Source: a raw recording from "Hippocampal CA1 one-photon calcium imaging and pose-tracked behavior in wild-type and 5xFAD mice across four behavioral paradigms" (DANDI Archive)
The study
A collection of one-photon miniscope recordings from dorsal hippocampal CA1 of wild-type and 5xFAD mice in open-field and contextual fear tasks, for asking how CA1 cells represent place, movement, objects and context.

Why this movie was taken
It is one of many recordings. A male wild-type C57BL/6J mouse, 8 months old, freely explores a 44 x 44 cm arena with four fixed objects, day 2 of 4; no drug is listed. GCaMP6s (AAV, CAG promoter) brightens as calcium rises in neurons, viewed through a GRIN lens. Left: fluorescence at fixed contrast. Right: local dF/F above each pixel's 30th percentile, diffuse background subtracted, black 0 to white +45.4%; field-wide changes show only on the left. The clip runs 0 to 59.52 s, starting 133 s into the session; 169 frames, about 0.35 s apart, each averaging 7 raw frames, so fast events are blurred. Pixels are 2.53 µm. Frames were rigidly motion-corrected; bleaching was not corrected; compression leaves blocky texture. The animal is not shown. Scored: object 4 at 20.2-21.5 and 29.3-30.5 s, object 3 at 36.5-38.0 and 44.0-45.4 s, object 2 at 46.7-47.6 s, object 1 at 49.7-50.6 s; rearing 8.0-8.5 and 53.2-53.9 s.

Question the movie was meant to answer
Which CA1 cells change fluorescence, when and where, and does this relate to the mouse's position, movement or object visits?

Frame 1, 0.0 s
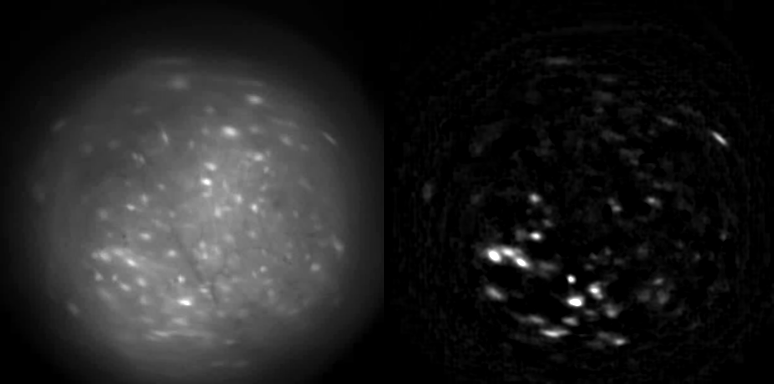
The neurons of dorsal CA1 form a thin, densely packed sheet, seen here through the GRIN lens, and a sparse subset holds raised calcium as the clip opens. Most are presumably pyramidal cells, although CAG does not exclude interneurons. In CA1 generally, pyramidal cells integrate CA3 and entorhinal input and fire in bursts when the animal enters a preferred place. Each burst opens voltage-gated channels, and the calcium that enters brightens GCaMP6s, which fades over a second or more and so outlasts the spikes. With the mouse exploring four fixed objects on day 2, the recording asks which cells join at which moments.

Many somata are visible in raw fluorescence, with a dark, branching blood vessel crossing among them, but far fewer exceed their own baseline. The strongest are a row of three neighbours and a looser group across the vessel-side tissue toward the same margin; one lone cell is active at the opposite rim. Several bright somata nearer the centre show almost no dF/F, so they probably carry more indicator or resting calcium rather than a current transient. No object visit or rearing is scored now, so this ensemble may reflect place, movement or leftover calcium from earlier firing; one frame cannot tell.

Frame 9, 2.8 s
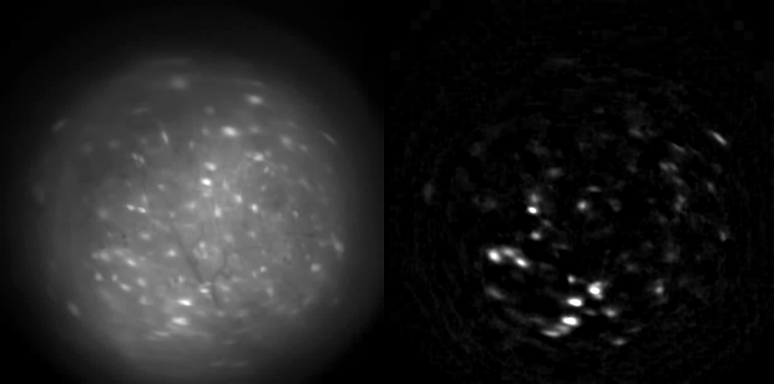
The active ensemble is turning over: a few CA1 neurons begin new calcium transients while much of the opening group decays. One cell beside the fading pair above the row of three is near baseline until 1.4 s, then bright within one sample (about 0.35 s) and still bright at 2.8 s, as expected if a brief spike burst loaded it with calcium. A faint thin streak leads away from it at 1.8 s and then weakens, possibly a filled dendrite or axon. Near the vessel, one neuron climbs in steps from about 1.1 s and an already active neighbour strengthens by 1.8 s, suggesting repeated bursts; a weaker cell nearer the centre joins by 2.5 s.

Meanwhile the row of three, the small cell by the vessel and the lone rim cell dim gradually, without new rises, so their signal was probably largely leftover calcium, as suspected. Staggered onsets fit a moving animal crossing successive place fields, but no object visit or rearing is scored and position is unseen.

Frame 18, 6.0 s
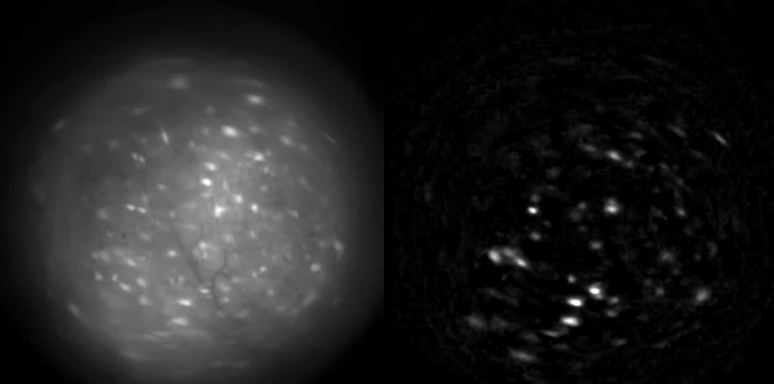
Activity in the CA1 sheet is shifting from the vessel-side group toward cells nearer the centre and opposite side, although the two overlap. One central neuron, barely above baseline at 3.5 s, climbs over successive samples to about 5.0 s and is still bright at 6.0 s. It also brightens in raw fluorescence, so this is a real transient. The stepwise rise suggests several bursts adding calcium faster than pumps and buffers remove it. A second cell, farther from the vessel, and another near the rim become clear by 5.0 s; the rim cell is already weaker at 6.0 s.

The vessel-side neuron that had been strengthening stays high until about 3.9 s, then declines, while two neighbours remain bright, by continued firing or slow GCaMP6s decay. The weaker near-central cell that joined earlier also fades. Staggered recruitment again fits movement through different place fields, but with position unseen and no scored behaviour, internally generated activity remains possible.

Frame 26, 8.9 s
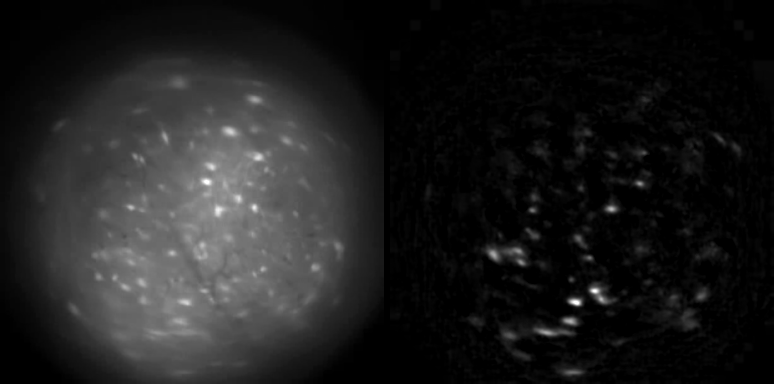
CA1 recruitment continues, with sources near the lens margin rising around the scored rearing (8.0-8.5 s), which took place in a corner. Beyond the vessel-side cells, an elongated band becomes clear by 8.5 s and nearly doubles by 8.9 s, in raw fluorescence too. Farther along the margin, a fainter source leaves baseline at about 8.1 s, with the rearing, and reaches some 12-15% above it by 8.9 s. Both could be stretched somata or processes gaining calcium, perhaps as posture, place or visual input changed; tissue shift, well under a cell width there, is a weaker explanation. One event cannot establish tuning. A separate cell farther out at the same margin was already up by 7.1 s, so rearing did not trigger it.

Near the centre, one neuron is inconspicuous at 6.4 s, bright by 7.1 s and fading by 8.5 s, the quick rise and slower fall expected of a brief burst. The central neuron stays high to about 7.8 s, then dims. Vessel-side neurons remain bright; beside one, a curved extension is probably a dendrite filled with calcium or an adjoining cell. The steadiest of these neurons falls smoothly, from 48 to 40% above baseline since 6.0 s, so slow clearance of earlier calcium accounts for its persistence without further firing.

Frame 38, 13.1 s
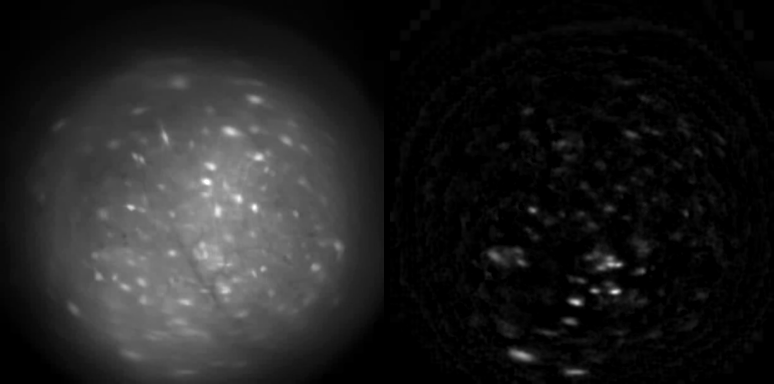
The vessel-side CA1 population is changing membership: the cells active around rearing decay as new ones fire beside the vessel. The elongated band near the margin fades over several seconds rather than snapping back after rearing, favouring calcium clearance over a brief tissue shift. The central neuron also dims, and the curved extension fades over the same seconds as its neighbouring cell, which weakly supports a dendrite.

New onsets are staggered. One cell beyond the vessel rises by 10.3 s and stays up to about 12.4 s; a marginal neuron climbs from about 10.5 s, peaks near 12 s and is still strong. A neuron nearer the vessel brightens by 12.4 s, then a tight cluster and another cell below it appear by 13.1 s, with raw brightening too. This could be near-synchronous firing of neighbours, perhaps from shared input, but the vessel branches also blur there, so a focus or blood-flow change could contribute. The most persistent neuron keeps sinking smoothly, from about 40 to 29% above baseline, so leftover calcium explains it better than continued firing. No visit or rearing is scored here; the mouse has been by the wall since 10.7 s.

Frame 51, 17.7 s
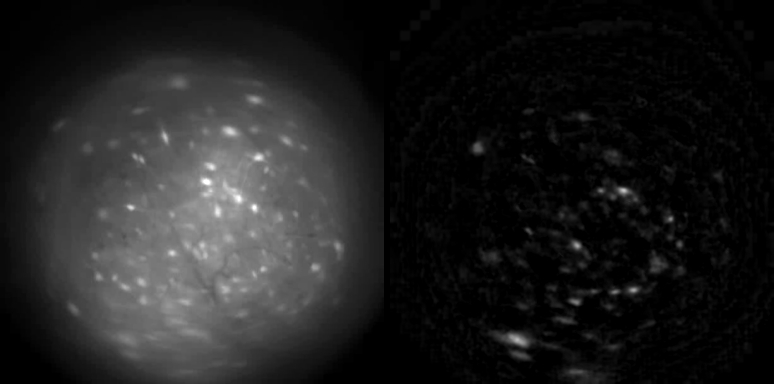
[17.7 s] The CA1 ensemble turns over again, with activity passing from the vessel-side cells to the centre and margin. By 13.8 s a third neuron joins the row beside the vessel, while a pair beyond the centre, some central cells and a lone cell near the opposite rim also rise. The pair largely fades by 15.6 s, consistent with brief bursts, but the rim cell remains active, suggesting repeated firing. The row dims slowly, its newest member lasting best.

Later, a second elongated marginal source appears by 15.6 s and strengthens as its neighbour decays. A curved central group, faint at 15.6 s, is bright by 17.0 s in raw fluorescence too, perhaps adjacent somata or a filled process. Another central cell appears by 17.7 s.

The tight cluster fades as the vessel branches sharpen again, strengthening the focus-shift explanation for part of its signal; the row outlasts that change, favouring real calcium. Object 4 is not scored until 20.2 s, so these onsets cannot be assigned to a visit.

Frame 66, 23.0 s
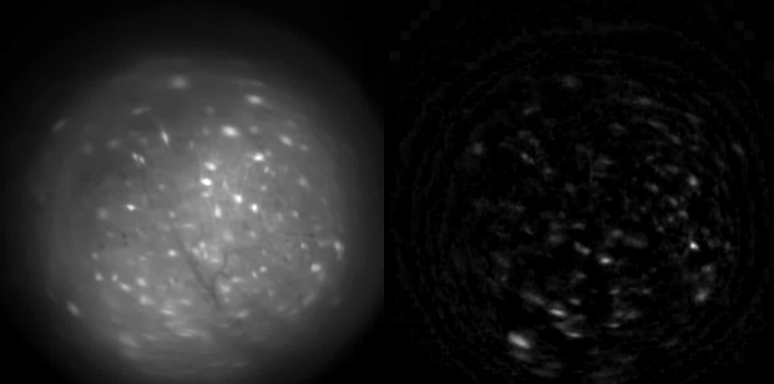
CA1 activity thins out around the object 4 visit (20.2-21.5 s), with no strong new ensemble during it. The central cell that appeared at 17.7 s peaks near 18.4 s, then decays, as after a brief burst. A faint tail beside it lingers to 20.5 s; a neighbouring spot is clear by 21.3 s, probably an adjoining cell. The curved central group fades by 20.5 s, while an elongated source beyond it rises by 18.4 s, stays high at 19.5 s, then declines.

One neuron toward the rim on the branch side of the vessel is up by 19.5 s, before the visit, peaks as contact begins and fades through it. That timing could reflect approach or place, but one visit cannot establish object tuning. The elongated marginal source peaks near 19 s, just before the visit, then loses about a third of its signal by 23.0 s; slow calcium clearance is enough to explain its persistence.

By 23.0 s, about a second after the mouse passes from the wall to the arena centre (21.7 s), a cell beside the vessel and two near the branch-side rim brighten. The vessel trunk also looks sharper and finer branches change, so a focus shift may contribute to these late signals.

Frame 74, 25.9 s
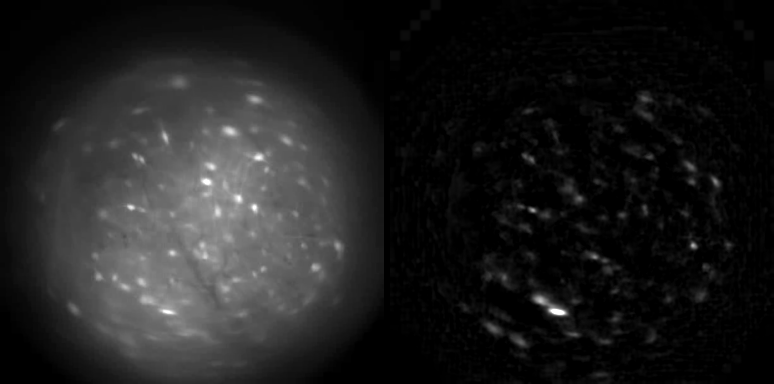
One CA1 neuron near the margin fires hardest in this interval, inward of the elongated source that is now fading. It climbs from 18% above baseline at 23.0 s to 50% by 24.1 s and 60% by 24.8 s, with clear raw brightening, then barely declines. A climb lasting nearly 2 s suggests several bursts; the flat top that follows fits slow calcium clearance as well as continued firing. A neighbour beside it strengthens more slowly from 24.4 s.

Beside the vessel, the cell that brightened after the object 4 visit peaks near 23.4 s; an adjoining source joins by 24.1 s and outlasts it as both decay. This succession argues for real calcium in neighbouring cells rather than focus change alone. On the opposite side of the vessel, another neuron is near baseline at 23.4 s, bright by 24.1 s and fading by 25.5 s, the course of a brief burst. It is the cell that fired just as abruptly at 1.8 s, so one neuron returns after more than 20 s.

No object visit or rearing is scored. The mouse crosses the arena centre until 25.1 s, but that returning neuron first fired by the wall, so it does not mark one broad zone.

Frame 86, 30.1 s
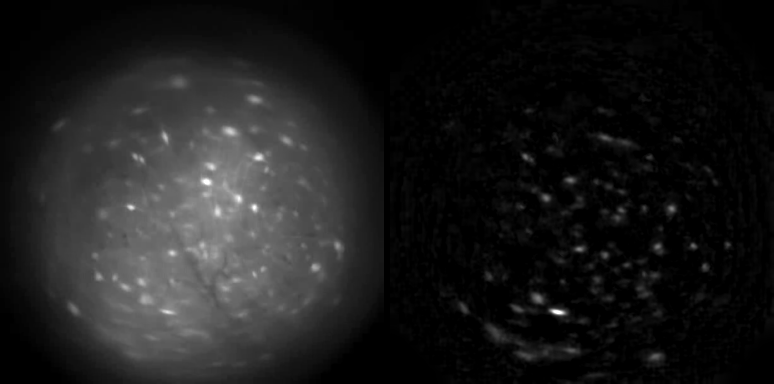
CA1 cells on the branch side of the vessel and near the centre join in succession as the mouse enters a corner (28.1 s), just before the second object 4 visit (29.3-30.5 s), while the marginal neuron's calcium declines slowly. A loose cluster appears beside the vessel by 27.3 s; one neuron there is bright at 28.0 s and weaker by 28.7 s, as after a brief burst. Another in it is the central cell that fired at 17.7-18.4 s, also shortly before object 4; among so many cells, one such coincidence is expected by chance. A neighbour farther from the vessel rises by 28.0 s, peaks near 28.7 s and fades during the visit, as a central cell flashes at 28.7 s. Another toward the branch-side rim is clear by 29.4 s and persists. These onsets could reflect approach or place, but most precede scored contact.

The marginal neuron still stands out, though its raw signal has dropped; its neighbour peaks around 27.3-28.0 s, then fades, consistent with firing that is ending. By 30.1 s the vessel branches sharpen as many weak spots and a broad marginal band appear, so focus shift probably contributes to those, less so to the staggered bright transients.

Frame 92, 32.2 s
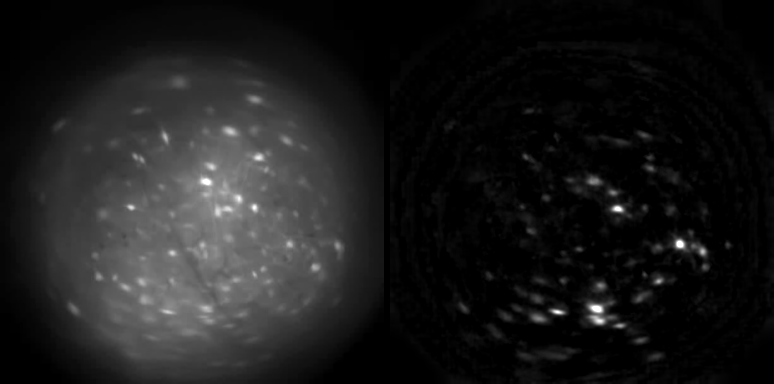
A new CA1 ensemble fires almost together, about a second after the second object 4 visit ends (30.5 s). A neuron near the branch-side rim starts first, faint at 31.2 s, clear at 31.5 s and very bright by 31.9 s, with smaller neighbours. A central cell and a tight pair beyond the vessel's base begin by 31.5 s and are far brighter at 31.9 and 32.2 s, with raw brightening too. Their summed rise is greater than chance alignment of independent cells would give, which supports a shared drive. The rim and central cells also brightened at other times without each other, so this is not a fixed group.

The mouse leaves the corner for the wall at 31.1-31.2 s, so a newly entered place fits. Its mean speed over 30-32 s is only about 2 cm/s, so an internally generated burst, as during a pause, also fits; field potentials would be needed to tell.

The vessel branches blur again over the same second, so focus shift may contribute, especially to the streaky marginal spots. It explains the strong compact transients less well, since they differ in onset and size. The many weak spots and marginal band seen at 30.1 s fade as the branches blur, supporting their focus origin. The long-active marginal neuron continues its slow decline.

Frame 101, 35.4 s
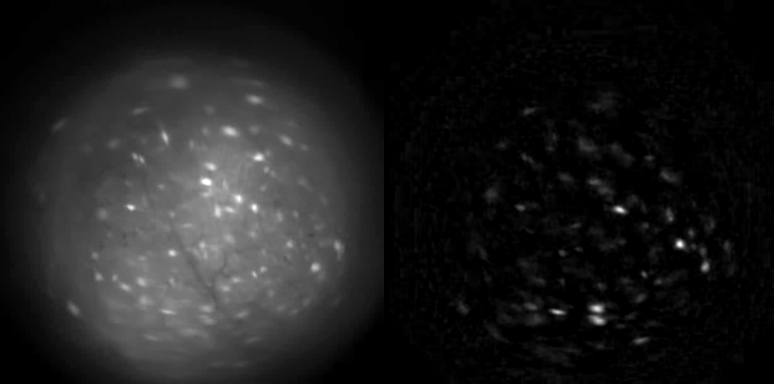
The ensemble that fired together after the second object 4 visit is now clearing its calcium, at rates that differ between cells. The branch-side rim neuron falls from 54 to about 42% above baseline by 34.7 s and 35% by 35.4 s. In the pair beyond the vessel's base, the initially stronger cell dims until it roughly matches its partner, which holds up better. The central cell falls by about 33.3-34.0 s, then recovers slightly at 34.7 s, probably a second burst, since decay alone cannot reverse. The shared onset therefore gives way to separate firing histories.

Recruitment is modest: a source inward of the rim emerges by 34.0 s and is clearer by 34.7 s, and a small cell beside the rim neuron strengthens by 35.4 s. As the vessel branches sharpen again, the streaky marginal spots fade and broad faint patches appear, probably from changing focus; the compact transients survive this, supporting real calcium. Object 3 is not scored until 36.5 s.

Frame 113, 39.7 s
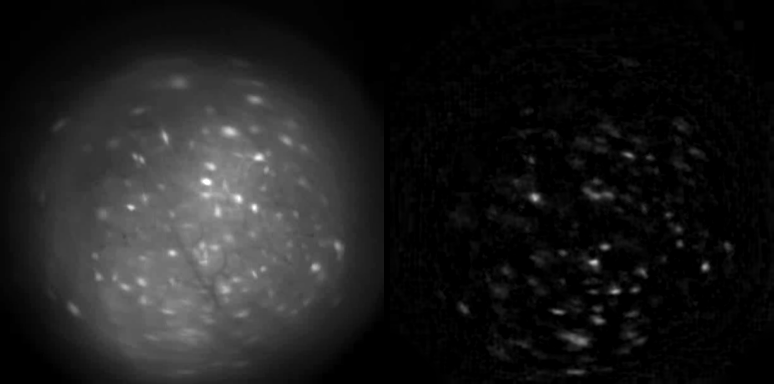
One CA1 neuron beside the vessel branches fires during the first object 3 visit (36.5-38.0 s). It is near baseline at 36.1 s, clear at 36.8 s and brightest at 37.6 s, in raw fluorescence too, then decays to half in about 2 s, as expected of a short run of bursts followed by calcium clearance. This timing fits the object, the place around it or a change in movement; the visit at 44.0 s will show whether the response repeats.

Recruitment continues after contact, with the mouse in the arena centre from 37.5 s. Two cells nearer the vessel's base rise by 38.3 s, and the stronger begins fading by 39.7 s. They are two of the row that fired at 13-14 s, when the mouse was by the wall, so the pair recurs without a common scored event. A neighbour of the visit-active neuron and a cell across the vessel are then bright, while a curved central group appears, some 60 µm from the one seen at 17.0 s and so a different set. This sequence could follow the mouse leaving the object.

The previous ensemble mostly clears: the rim neuron, the central cell and the pair all dim, but the small cell beside the rim neuron persists. Broad, streaky marginal spots return, probably partly through focus change.

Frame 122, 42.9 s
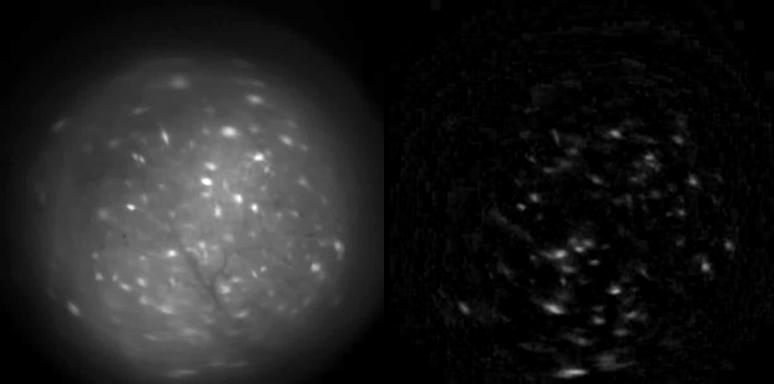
CA1 activity passes from cells active around the first object 3 visit to new sources beside the vessel, about a second before the second visit (44.0 s). First, a neuron near the vessel's base rises again to very bright by 40.4 s, then fades gradually but remains clear, as expected of a burst followed by slow calcium clearance. The visit-active neuron, the cell across the vessel and the curved central group dim meanwhile. An elongated source at the far margin climbs from about 39.3 s to a peak near 41.5 s, then sinks slowly.

Across the vessel trunk, a broad curved patch appears at 40.4 s and weakens by 41.1 s, too diffuse to assign to one cell. From 42.5 s, the marginal neuron that fired hardest at 24 s brightens again, more weakly; both times the mouse had entered the arena centre within a second or so. By 42.9 s three compact cells beside the trunk leave baseline together. These onsets could reflect approach or place. The vessel sharpens only slightly and a faint streak appears beside it, so focus shift may colour the diffuse signals but hardly explains the compact ones.

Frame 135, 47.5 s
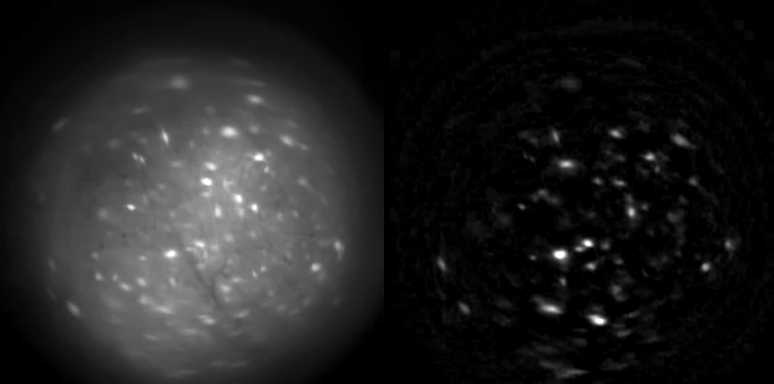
Three neighbouring CA1 sources beside the vessel fire strongly around the second object 3 visit (44.0-45.4 s), but their activity is not confined to contact. Two are weak or moderate at 42.9 s and very bright by 43.6 s, before contact; a smaller source between them also strengthens. The strongest brightens in raw fluorescence too, peaks near 44.6 s and then eases from 52 to 45% above baseline, so slow clearance can sustain it. Adjacency alone is no sign of shared tuning: in mouse CA1, neighbouring place cells are no more alike than distant ones (PMC12933062).

The neuron active in the first visit is not one of the three. It lies across the trunk and rises again at 45.3-45.7 s, about half as strongly and only as contact ends. This partly repeats its response, but one cell among so many could do so by chance.

Near the vessel's base, the neuron that fired with the pair at 31.9 s is bright by 46.1 s, before the object 2 visit (46.7-47.6 s), and strengthens during it. A curved central group also emerges between visits, then fades; a source toward the branch-side rim appears by 46.1 s, and an elongated central cell strengthens by 47.5 s. The vessel branches blur at 44-45 s and partly recover, but the trio outlasts this, arguing against focus as its main cause.

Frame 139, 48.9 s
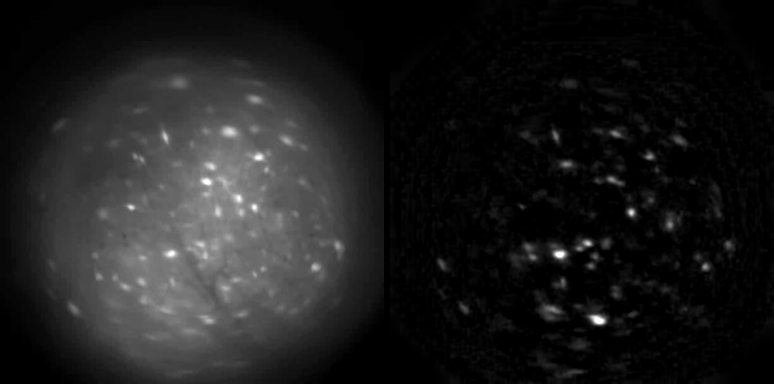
Most of the CA1 ensemble from the object 2 visit is clearing calcium after contact ends (47.6 s), but the vessel-base neuron gains more. Its signal climbs from 46 to 55% above baseline between 47.5 and 48.2 s, which needs a further burst, then only begins to fall. The strongest of the vessel-side trio looks nearly as persistent but is sinking slowly, from 45 to 38%, as clearance alone would do, while its partners fade faster. Since the vessel-base cell was active before the visit and rises again as contact ends, its firing is not confined to contact, which leaves place or movement open.

New recruitment is weaker. Near the centre, a small source strengthens into a short streak by 48.2-48.5 s, either two adjoining cells or a filled process. A soft source farther toward the branch-side rim emerges by 48.5 s, and a hazy cluster beside the strongest trio member by 48.9 s. Their blurred outlines suggest cells below the focal plane, or scattered light. All precede the object 1 visit (49.7 s), so they could accompany travel between objects.

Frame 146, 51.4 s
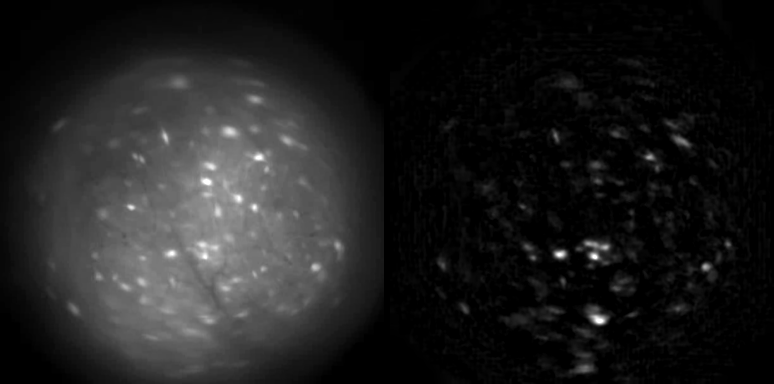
A cluster of CA1 neurons among the vessel branches, across the trunk from the strongest trio member, gains calcium around the object 1 visit (49.7-50.6 s). One source emerges by 49.6 s and is clear by 50.3 s; it is the neuron that fired at the first object 3 visit and more weakly at the end of the second, so its firing is not specific to one object. With its neighbours it forms a bright row by 51.0 s, and a compact cell beside them brightens most by 51.4 s, in raw fluorescence too. Staggered onsets that build after contact ends suggest successive bursts, perhaps linked to place or departure rather than contact alone. The compact cell also fired at 24.1 s; on both occasions the mouse was in the arena centre.

An elongated source toward the opposite rim strengthens at 49.6-50.3 s, then fades, a closer match to the visit, though it began rising beforehand. The central cell bright at 48.9 s clears by about 50.3 s. The strongest trio member declines slowly, and the vessel-base cell, still bright, falls from 52 to 41%, with no further rise at this visit.

The vessel trunk sharpens late in the interval, so the round, mottled patch beside it and the broad marginal streaks probably reflect focus; part of the cluster's rise may too.

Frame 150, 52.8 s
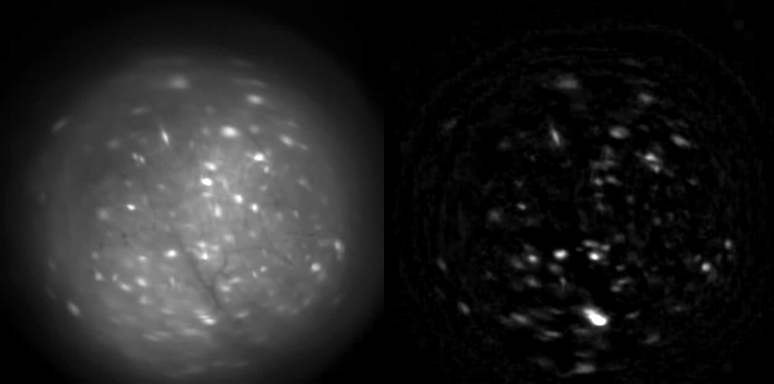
The vessel-base neuron gains still more calcium while the cluster that formed around the object 1 visit clears. Its signal jumps between 51.7 and 52.1 s and goes from 41 to 78% above baseline by 52.8 s, as a fainter source on its flank brightens, merges with it and begins to fade. This is a new burst, since decay alone cannot reverse; the flank's separate course suggests an adjoining cell or process. It follows the mouse's move from the arena centre to the wall at 51.6 s. In the cluster, the row dims steadily while the compact cell holds almost level; the strongest trio member also declines slowly.

Beyond that trio member, a small cell strengthens by 52.1-52.4 s and stays up, with weaker neighbours. All of this precedes the rearing at 53.2 s, so rearing did not trigger it.

By 52.8 s many weak spots appear, a thin streak lengthens and the round patch breaks into smaller spots. The vessel sharpens slightly and the whole field brightens, so focus or background change may account for those, but vessel contrast shifts too little to explain the near doubling of the vessel-base cell.

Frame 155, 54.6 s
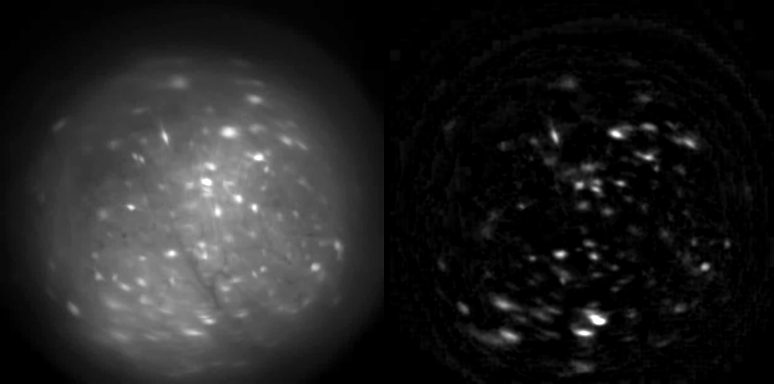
CA1 recruits new cells during and just after the rearing (53.2-53.9 s) while the earlier vessel-side activity declines. A neuron beside the vessel-base cell, toward the margin, is faint at 53.5 s, clear by 53.9 s and very bright by 54.6 s, brightening in raw fluorescence too. Its steady climb suggests repeated bursts, separate from its neighbour, whose signal slowly contracts as calcium clears. Near the centre, a small group emerges by 54.2 s and strengthens by 54.6 s, as a neuron on the far side of the centre and its neighbours also brighten. The compact cell in the object 1 cluster fades, whereas the strongest trio member changes little.

Elongated marginal sources strengthen from 53.5 s. One sits within a few micrometres of the faint marginal source that left baseline with the first rearing, and again it starts within a few tenths of a second of the behaviour, this time more strongly (about 33% by 54.6 s). This is a candidate repeat. However, both rearings took place in a corner, two events are few, and a repeat in some cell is not very unlikely by chance, so posture, place and coincidence remain open. The more obvious band from the first rearing does not return. Fine vessel branches blur meanwhile, so focus shift may contribute to the streaks and the central haze, less to the compact onsets.

